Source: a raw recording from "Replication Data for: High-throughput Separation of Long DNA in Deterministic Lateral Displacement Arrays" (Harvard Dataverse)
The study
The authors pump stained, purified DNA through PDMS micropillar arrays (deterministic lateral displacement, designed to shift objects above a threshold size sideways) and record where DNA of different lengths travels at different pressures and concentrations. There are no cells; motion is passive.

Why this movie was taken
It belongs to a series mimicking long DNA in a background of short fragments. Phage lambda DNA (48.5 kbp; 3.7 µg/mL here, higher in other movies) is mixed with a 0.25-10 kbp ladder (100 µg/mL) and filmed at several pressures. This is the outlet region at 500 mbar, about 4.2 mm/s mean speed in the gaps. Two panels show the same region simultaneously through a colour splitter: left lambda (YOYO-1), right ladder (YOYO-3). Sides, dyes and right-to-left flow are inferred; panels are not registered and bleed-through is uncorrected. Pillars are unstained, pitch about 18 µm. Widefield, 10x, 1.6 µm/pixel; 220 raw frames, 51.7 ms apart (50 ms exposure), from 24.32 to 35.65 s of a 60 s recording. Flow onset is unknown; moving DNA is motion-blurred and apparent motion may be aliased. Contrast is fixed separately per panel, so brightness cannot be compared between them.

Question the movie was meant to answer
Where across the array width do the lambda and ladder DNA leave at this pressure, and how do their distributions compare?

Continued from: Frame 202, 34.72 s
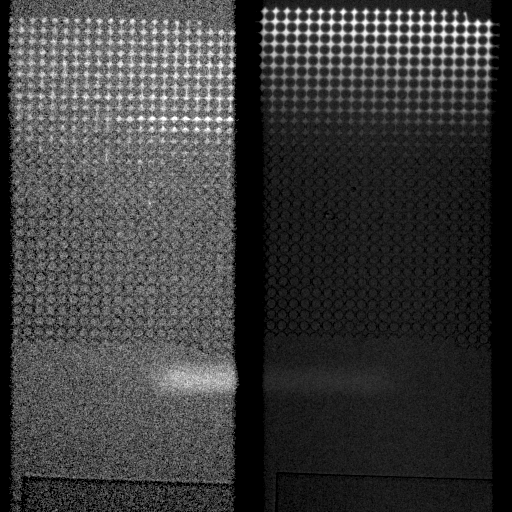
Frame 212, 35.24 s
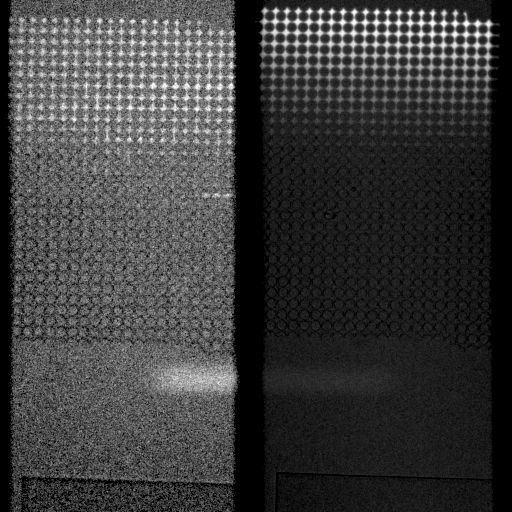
Lambda's main stream moves inward to lane twelve after the lane-ten and lane-eleven pulse leaves, with two compact groups taking that path in succession. The old pulse occupies mainly the downstream half of its lanes by 34.87 s, without an obvious transfer between them. In lane twelve, a run of about seven pools is upstream at 34.98 s and downstream by 35.08 s, roughly the usual 2 mm/s. A second, shorter run enters by 35.13 s and reaches mid-view by 35.24 s, roughly 1.2 mm/s. Both are probably tight clusters of coils, the second perhaps in slower fluid nearer a surface. Other lambda still fills lanes seven to nine.

About seventeen lanes in, a thin trace some three pitches long enters at 35.24 s, on the path of the two slow objects at 33.06-33.58 s. That lane also carried an object near 26.2 s and a faster one near 28.5 s, which makes a recurring path for rare, strongly displaced lambda coils or clumps more plausible than coincidence. No ladder counterpart is obvious, and the main ladder profile is unchanged.

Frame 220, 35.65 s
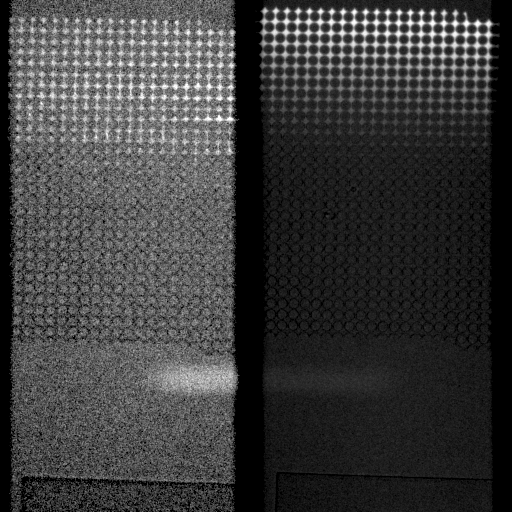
A strongly displaced lambda coil or clump, the one entering lane seventeen at 35.24 s, crosses the whole view without stepping back toward the array edge. Bumping would give this, although over twenty pitches at a row shift of 1/50 many zigzagging coils would not step either. It advances about three pitches in each of the first steps (roughly 1 mm/s), leaves only a one-to-two-pitch trace at 35.39 s, then gains about four pitches per frame (about 1.4 mm/s) and is gone by 35.54 s. The short trace suggests brief drag at a pillar or in slow fluid. Any ladder counterpart is very faint; debris remains possible.

The main lambda stream first swings outward: lane seven is lit across the view at 35.39 s, then mainly in its middle and downstream parts by 35.49 s. New DNA then enters lanes twelve and thirteen, and a bright run enters lane ten at 35.65 s.

The ladder still peaks at the edge. Averaged over the whole recording, it falls to half its peak by about lane six, whereas lambda stays nearly level to about lane nine and falls to half by about lane twelve, with a rare far tail. Lambda therefore reaches about twice as far inward but overlaps the ladder substantially, so separation here is partial.

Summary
Pressure drives DNA through tilted pillar rows. Coils that behave as small zigzag with the flow, and effectively larger ones are bumped sideways. From 24.32 to 35.65 s the ladder left as a steady stream, densest at the array edge and fading by about lane twelve.

Lambda left as a broad background, nearly even over the outer nine lanes, carrying trains that shifted mostly among lanes six to thirteen: lane ten recurrently (26-28 s), lane nine (31.46 s), lane thirteen (34.05-34.20 s). The trains moved along the pillar rows at about 1.9 mm/s, crossing the view in about 0.2 s. This is normal for 4.2 mm/s in the gaps, because fluid slows in the wide pools between them. Rare objects travelled farther inward: one stepped a lane back toward the edge (25.5 s), others paused at pillars (27.4-27.5, 29.0-29.1, 30.2 s), and at least five used lane seventeen. The steady main ladder profile argues against changing flow.

At 3.7 µg/mL, undiluted sample holds about 0.07 lambda coils per µm³, or tens per pillar cell if channels are several micrometres deep. Individual coils therefore probably form the background, and bright runs are more likely clusters or unusually large DNA.

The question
Largely answered. On average the ladder peaks two lanes in and halves by about lane six. Lambda stays near its peak to about lane nine, halves by about lane twelve and trails to lane seventeen or beyond. Lambda reaches about twice as far inward, but separation is partial. Such intermediate displacement resembles particles near the critical size (PMC12177873), though a mixture of bumped and zigzagging DNA would look similar.

Bleed-through limits the overlap estimate. Ladder light could inflate lambda signal near the edge. Conversely, lanes seven to thirteen of the ladder panel flicker in step with lambda, so perhaps half of the ladder's faint tail there is a lambda echo. In companion movies of the same mixture, lambda's half-level lies near lane sixteen at 200 mbar and lane eight at 2000 mbar, against about seven and six for ladder, so higher pressure appears to shrink lambda's displacement.

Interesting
1. Lambda arrives in trains while the main ladder stream stays steady (28.7-28.9, 34.6-34.9 s). With 60-fold more lambda, in a companion movie, lanes still fluctuate by at least about 10%, not the roughly 3% expected if these were independent coils. Lambda may entangle, aggregate or join through its cohesive ends. DNA waves are known in pillar arrays at 400 µg/mL, about four times overlap (PMC10893274), so they could contribute there but less readily here. Confidence is high for bursts, low for cause. Heating and rapidly cooling lambda before staining, or filming lambda alone across dilutions, would test this.

2. Several far-displaced objects move at 0.6-1.0 mm/s, well below the trains, and some pause at pillars, while others move at 1.5-3 mm/s. Clumps could be bumped more and slowed by pillar or wall contact; debris remains possible. Confidence is high for the speeds, low for identity. Keeping a lane for twenty pitches does not prove bumping, because a zigzagging coil steps only once in about fifty. A longer field of view, with DNase-treated and DNA-free controls, would help.

3. Lambda trains have a faint, simultaneous match in the same ladder-panel lanes, as in lane thirteen at 34.05 s. Bleed-through is likeliest, but YOYO-3 transfer to lambda, or fragments carried with clusters, is possible. Confidence is high for the match, low for its cause. Singly stained samples and swapped dyes would separate these.

